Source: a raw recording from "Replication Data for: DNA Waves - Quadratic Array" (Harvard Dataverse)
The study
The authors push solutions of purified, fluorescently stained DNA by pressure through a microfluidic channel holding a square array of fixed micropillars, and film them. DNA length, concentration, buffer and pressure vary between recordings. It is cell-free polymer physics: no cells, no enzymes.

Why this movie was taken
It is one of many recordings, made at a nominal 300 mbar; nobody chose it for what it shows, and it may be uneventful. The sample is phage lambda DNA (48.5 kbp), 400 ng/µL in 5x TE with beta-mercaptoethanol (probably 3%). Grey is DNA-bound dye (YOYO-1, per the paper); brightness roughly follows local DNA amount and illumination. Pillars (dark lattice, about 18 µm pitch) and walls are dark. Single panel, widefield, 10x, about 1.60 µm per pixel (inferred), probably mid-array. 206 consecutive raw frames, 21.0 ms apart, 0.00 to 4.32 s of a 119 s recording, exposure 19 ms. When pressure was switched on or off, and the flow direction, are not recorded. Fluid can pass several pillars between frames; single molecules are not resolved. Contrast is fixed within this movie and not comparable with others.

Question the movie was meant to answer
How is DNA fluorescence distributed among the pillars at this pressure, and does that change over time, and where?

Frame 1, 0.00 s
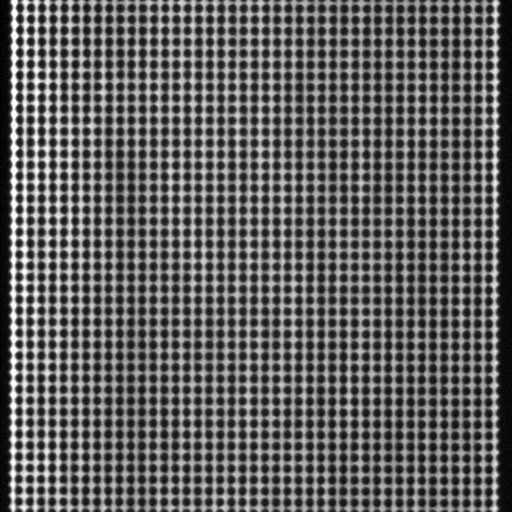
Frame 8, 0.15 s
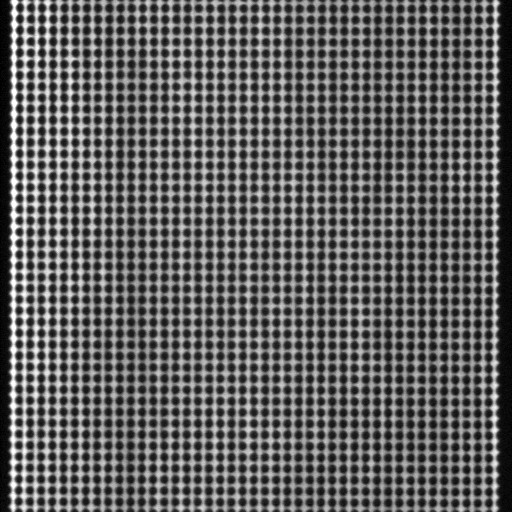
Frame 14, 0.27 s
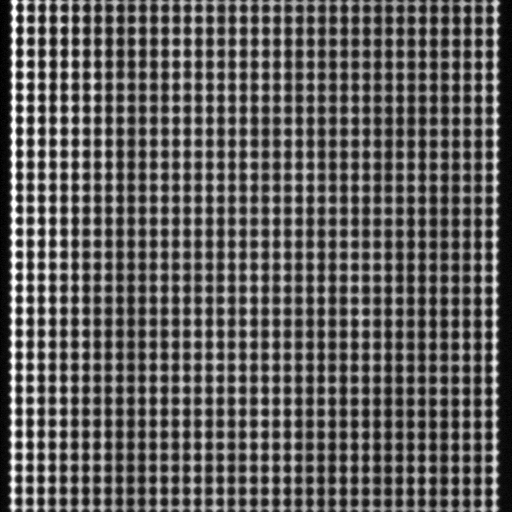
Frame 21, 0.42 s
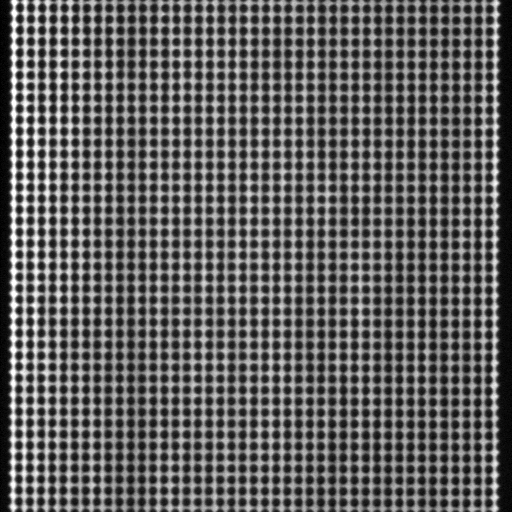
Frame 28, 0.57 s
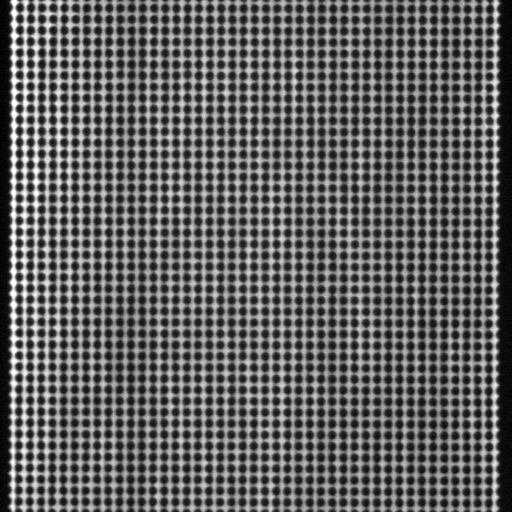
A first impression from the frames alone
A faint, regular wave of DNA fluorescence travels upstream through solution that is moving downstream. Seen: each gap brightens and dims by about 3% roughly every 0.54 s. Crests lie about 15 pillar rows apart and move upstream at about 0.5 mm/s, while fine patches and a late bright object move downstream at 1.3-1.4 mm/s. Passive carriage cannot move a pattern against the flow. Inference: relative to the fluid the crests move at about 1.8 mm/s, so the pattern outruns the flow. Tension stored in stretched, entangled chains, passed from pillar to pillar, is the likeliest carrier, because published relaxation (about 1.4 s, PMC10893274) is much longer than the transit time per pillar. The background mentions no wave, and this one is too faint to notice in single frames.

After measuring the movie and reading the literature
Alternating DNA pattern between pillars marches upstream
In DNA solution pushed past a square grid of tiny pillars at two middle pressures, the slow pocket between each pair of pillars is brighter first on its left and then on its right about twice a second, opposite to its sideways neighbours, and the crests of this pattern move against the flow at about a third of the flow speed.

Limits first. The source paper could not be read. Frame rate was never varied, no velocity or Newtonian control exists, and all movies appear to share one device.

Concentrated lambda DNA is pushed past a square grid of pillars. Between successive pillars along the flow lie slow pockets (dead zones); between columns of pockets run fast lanes. The first reader saw a faint brightness wave moving against the flow. It is real and more structured than described.

Flow goes up the image. The advective ridge moves at 83.5 rows/s and slows to 21.8 at 100 mbar, and a bright object climbs about 18 px per frame. Against this, a sharp 1.85 Hz pattern with crests about 14 rows apart moves down at 26 rows/s, 0.46 mm/s. In raw pixels, without filtering, 41 of 41 dead-zone columns show the upstream lag, and shuffled controls fall far short.

The wave is not a uniform brightening. The signal sits at the two edges of each dead zone and reverses across its midline; each pocket is brighter on one side, then the other, and 40 of 40 sideways neighbours are opposed. The left-right difference has an rms of 19%; the reader's 3% is the lane average. Opposed neighbours exclude lamp flicker and camera banding. Whether pockets jump between two states or swing smoothly is open: harmonics are mostly sinusoidal.

At 400 mbar the wave recurs in 41 of 41 columns. At 750 mbar only 11 of 41 are upstream and neighbours are no longer opposed, because large downstream waves dominate. At 100 and 2000 mbar none is upstream. So the claim covers two pressures in one device. A quiet patch lies at nearly the same place at 300 and 400 mbar, suggesting a local device feature.

The reader's mechanism is only partly supported. Passive carriage cannot explain the direction, and an elastic origin is likely: the same group reports left-right switching of vortices between pillars, and it cites an upstream elastic wave at one cylinder. But phase speed is about 0.3 of flow speed at both pressures, and no modulation was seen travelling steadily upstream. A phase wave set by flow-controlled switching, coupled by pressure, fits as well as tension passed from pillar to pillar. "Outruns the flow" is a change of reference frame.

The nearest paper opened, PMC10893274, describes switching and downstream triggering, and no lane-alternating upstream wave in the passages read. Deciding tests: the full 119 s recording (this excerpt holds about eight periods), a second frame rate, tracer velocities, a short-DNA control and a second device.

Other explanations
1. KINEMATIC or pressure-coupled phase wave: upstream crests arise from flow-controlled refilling and switching, with pressure as coupling. For: near-constant ratio to flow at 300 and 400 mbar, no clear upstream envelope motion. Against: frequency per unit flow falls slightly (0.022 to 0.0195 cycles/row). Not excluded, about 35%; elasticity may still cause the switching.
2. TENSION WAVE travelling upstream (the reader's). For: a published upstream elastic wave at a single cylinder, cited in PMC10893274. Against: near-constant ratio to flow, inconclusive group velocity. About 35%.
3. STROBOSCOPIC ALIAS of a 46-50 Hz wave. Against: the true frequency would have to stay within about half a hertz between 300 and 400 mbar while flow rises by a third; the 19 ms exposure would cut it to about one seventh, making the true swing implausibly large. Not directly testable; about 3%.
4. LAMP FLICKER, ROLLING SHUTTER, DRIFT. Against: 40 of 40 neighbours opposed, no drift. Under 1%.
5. FORCING from pump or device ends. Against: lane alternation cannot come from uniform forcing; frequency varies by column, 1.5 Hz at the bright wall and 1.8-1.9 Hz in most others. About 5%.
6. ORIENTATION instead of DNA amount: brightness could change with alignment. Not tested; would change the meaning of brightness, not the wave.

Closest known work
NEAREST OPENED: PMC10893274 (long passages): same group, quadratic array, relaxation time 1.43 s. Same: flow switches left-right, DNA-poor vortices between pillars, frequency rises with flow. Differs: device-scale waves; in its sparse array shed blobs trigger collapse DOWNSTREAM; few instabilities at low flow; no lane-alternating or upstream wave in the passages read. It cites Qin et al. 2019 (J Fluid Mech, not opened) for an elastic wave propagating UPSTREAM from one cylinder. Left as new: the lane-alternating order across an array, its upstream phase, fixed wavelength at two pressures, and its disappearance where large waves dominate.
PMC10603618 (passages): triangular pillars, dead zones, vortex pairs; no upstream wave in the passages read.
PMC6368571 (passages): elastic waves between two obstacles; cross-stream according to PMC10893274.
PMC13176011 (passages): steady upstream recirculation, not a travelling pattern.
PMC9709659, PMC9852286, PMC6097603 (search openings only): asymmetric cylinder flow, channel elastic waves, cilia-like phase waves; no pillar array.

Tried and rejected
Rejected: camera or lamp banding (lane antiphase); drift; chance (shuffles); spatial alias from pillar sampling (pixel spectrum strongest at -0.066 cycles/row, only weaker lattice sidebands); a density wave uniform across lanes (adding neighbouring lanes cuts the upstream share from 85% to 22%).
Weakened: two-state switching. The real histogram is more two-peaked than a wave-plus-noise surrogate (kurtosis 2.18 against 2.52), but the harmonics are mostly sinusoidal.
Withdrawn: a clear repeat at 750 mbar. A fitted upstream component exists there (3.6-4.0 Hz, 14.5 rows), but the fit selects upstream motion, and only 11 of 41 columns are upstream in raw pixels with no negative neighbours.
Inconclusive: group velocity; ridge speed as a measure of flow at 750 and 2000 mbar (210 and 177 rows/s, a check: it falls as pressure rises, so it tracks waves there, not fluid); the 100 mbar lobe near 0.74 Hz, downstream in all columns.

